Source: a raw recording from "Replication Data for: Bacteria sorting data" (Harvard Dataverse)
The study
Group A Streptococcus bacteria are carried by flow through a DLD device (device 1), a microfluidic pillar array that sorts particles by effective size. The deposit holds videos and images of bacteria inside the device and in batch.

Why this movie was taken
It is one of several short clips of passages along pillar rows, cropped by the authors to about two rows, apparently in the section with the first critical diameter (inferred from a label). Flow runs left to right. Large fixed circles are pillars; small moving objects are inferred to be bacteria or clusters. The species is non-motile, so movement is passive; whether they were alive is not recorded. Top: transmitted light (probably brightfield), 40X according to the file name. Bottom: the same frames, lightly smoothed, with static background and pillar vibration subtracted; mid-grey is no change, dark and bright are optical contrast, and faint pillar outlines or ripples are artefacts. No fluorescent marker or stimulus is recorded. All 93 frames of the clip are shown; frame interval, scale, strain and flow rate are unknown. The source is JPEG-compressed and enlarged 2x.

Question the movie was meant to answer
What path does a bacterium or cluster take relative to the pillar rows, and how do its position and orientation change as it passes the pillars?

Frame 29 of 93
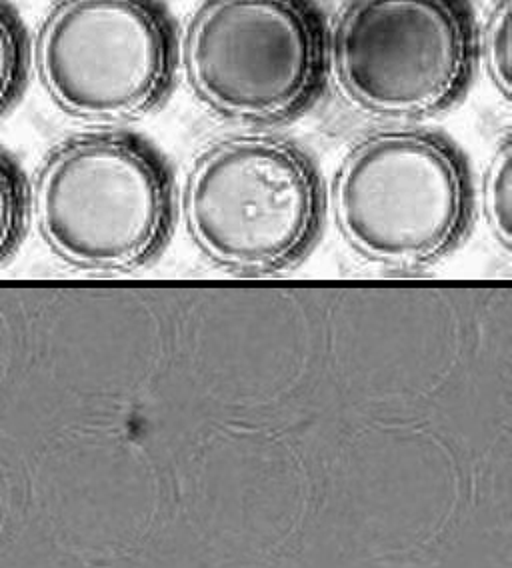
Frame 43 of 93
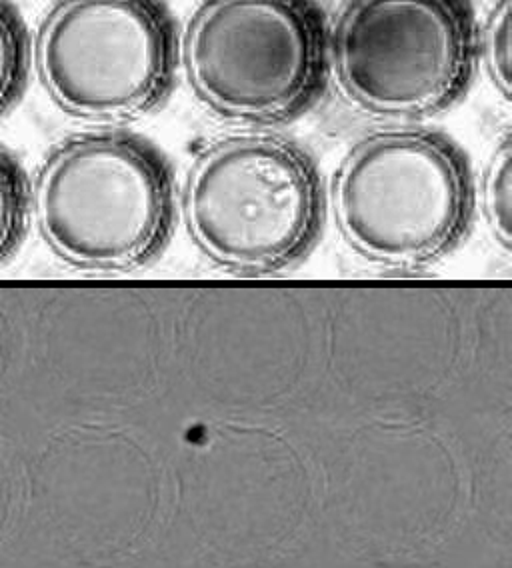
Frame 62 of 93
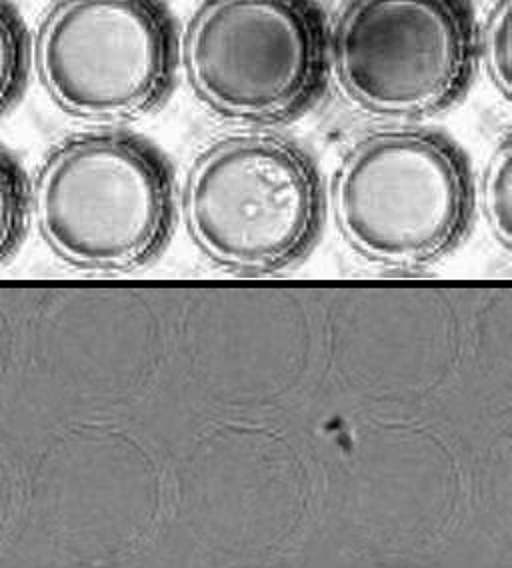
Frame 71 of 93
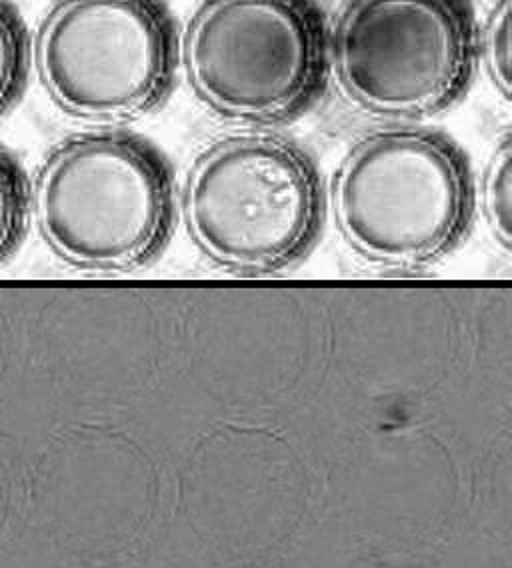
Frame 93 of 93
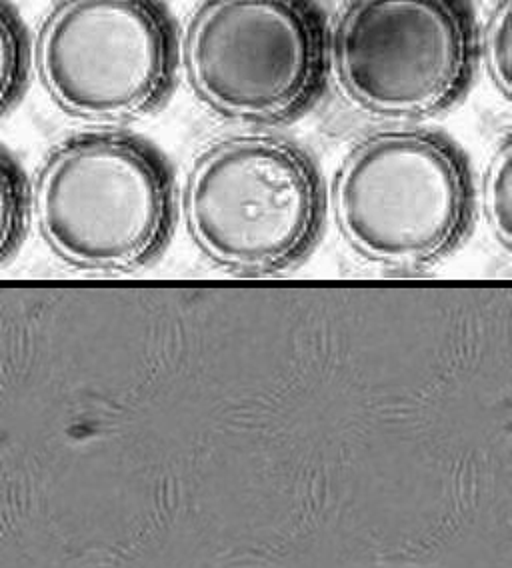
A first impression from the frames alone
The joined body opens from a sharp bend to a nearly straight chain-like form while crossing one gap. Seen: the object emerges with two or three unequal parts in a V or L (frames 77-82), then becomes a nearly straight oblique row with three apparent parts (frames 85-87). The parts advance together and do not separate. Established: streptococci form chains, and flow converging toward a constriction stretches objects along its axis. Inference: a flexible joint may be opening as the flow converges toward the fourth pillar, so effective size could depend on conformation as well as length. A rigid bent object turning out of the plane, or a focus change, could look the same.

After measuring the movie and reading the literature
Bent bacterial cluster looks straight after turning
In one clip, one small bacterial cluster carried between microscopic pillars changes its outline from an L to a nearly straight row, but a stiff bent cluster rolling over would give much the same images, so the clip does not show that it flexes.

Whether this cluster flexes cannot be decided from the clip: depth was not recorded, and the rigid-body test I could run also accepts a synthetic flexing chain.

What is seen: one cluster, probably three resolvable parts, passes four gaps. In one of the four its outline goes from an L to a nearly straight oblique row. The change is present in the subtracted and raw panels and in an independent background subtraction. The reliable range is frames 79-87: at 77-78 the trailing limb lies over the refracting pillar rim, and after 87 the body meets the image edge. The minor axis falls from 19.7 to 13.1 enlarged pixels while the extent goes from 36 to 41. Blob fits give an apparent angle opening from about 100 to 160 degrees with a steady arm sum.

What is untested is the cause. Projection alone could produce this outline change, and rim optics, smoothing, background subtraction and compression can alter it. One rigid bent triangle, chosen on gap 4, came close to unconstrained blobs in all four gaps (44 frames): 12.0, 6.5, 10.8 and 8.3% unexplained, against 11.5, 6.4, 10.2 and 8.1%. An in-plane hinge left 12.9, 7.7, 12.2 and 9.1%. With smooth motion required, the rigid body left 9.4-9.7% and the better hinges 9.8-9.9%. Against my reading, the rigid model has more parameters, its lightly smoothed path needs a 52-58 degree jump while the hinge path is smooth, its smooth fit is worse than the unsmoothed hinge, and a hinge that also tilts was not fitted. Rolling is therefore sufficient but not demonstrated.

Stretching by converging flow fits poorly. In gap 4 the body straightens mostly while slowing from 4.3 to 3.0 pixels per frame. In gaps 2 and 3 it becomes less elongated as it accelerates; gaps 1 and 4 show no clear relation, with gap 4 weakly positive. Speed is only a proxy for strain.

None of three other clips repeats the opening. Only one of them carries a comparable lobed cluster, which turns with a side lobe appearing and disappearing.

The source paper could not be read; the record says nothing about flexing. The nearest paper opened states that aggregates can change shape as they move through a DLD device, and another that tumbling changes effective radius. What remains is a description of one cluster: real, ordinary, most likely passive rotation of a bent body, with a flexible joint still possible.

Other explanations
1. A flexible joint opens (about 28%, including rival 2). For: fitted angle opens while the arm sum stays near constant; an in-plane hinge needs fewer parameters and comes within about 1-1.5 points of the rigid model in all 4 gaps; its path in gap 4 is smooth without any large jump, steps 0-16 degrees; streptococcal chains can bend (general knowledge). Against: not needed to fit any of the 4 gaps.
2. Stretching by converging flow (about 5%). Against: in gap 4 the body straightens mostly while slowing (4.3 px/frame at frame 80 to 3.0 at 85; speed against aspect Spearman -0.78, n=9). In gap 2 aspect falls with acceleration (-0.95, n=13), and in gap 3 (-0.85, n=14). For or neutral: gap 4 itself gives +0.55 for acceleration (p 0.13), and gap 1 gives -0.21 (p 0.44). Frames are autocorrelated, so p values are descriptive. Speed along the path is only a proxy; the local strain field was not measured.
3. Pillar-rim optics create most of the bend (about 8%). For: the trailing limb overlaps the dark rim and has a bright band; a compact body in other3 is drawn from about 20x16 to 28x16 px near a pillar top. Against: the L persists at frame 83, mostly in the clear gap.
4. Two separate bodies moving past each other (below 4%): the parts advance together with a steady arm sum.

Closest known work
Nearest: PMC13118485 (opened in passages), microsphere clusters in a DLD device. Its introduction says some shapes lead to chaotic motion and that aggregates 'can change shape dynamically as they move through the device', and it cites the same group's bacterial-cluster work. Same: changing cluster shape in DLD as an accepted idea. Different: it measures outlet statistics of microspheres; the passages read show no pillar-by-pillar outlines. What is left as new here is only a frame-by-frame description of one streptococcal cluster's outline.
PMC5052630 (opened in passages), red blood cells in DLD: tumbling gives a constantly changing effective radius. Same: projected shape and effective size change between pillars. Different: single deformable blood cells, not bacterial chains.
PMC4213443 (abstract only, not opened): deformability sorting of blood cells in DLD; no chains.

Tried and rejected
Frames 77-78 as evidence of a V: rejected (incomplete segmentation over the dark rim). Dividing by local background: strengthens the trailing limb but also the bright artefact, so not used for fits. Unpenalised rigid steps (up to 177 degrees): discarded as depth-mirror ambiguity and replaced by smooth-path searches. Blob angles in frames 53-66: not used, because the third blob jumps between ends. Pooled shape search over every second frame of all four gaps: best rigid shape tried 9.4%, best hinge tried 10.8%; coarse grids with different parameter counts, so supporting only. Speed-shape correlations: descriptive only.

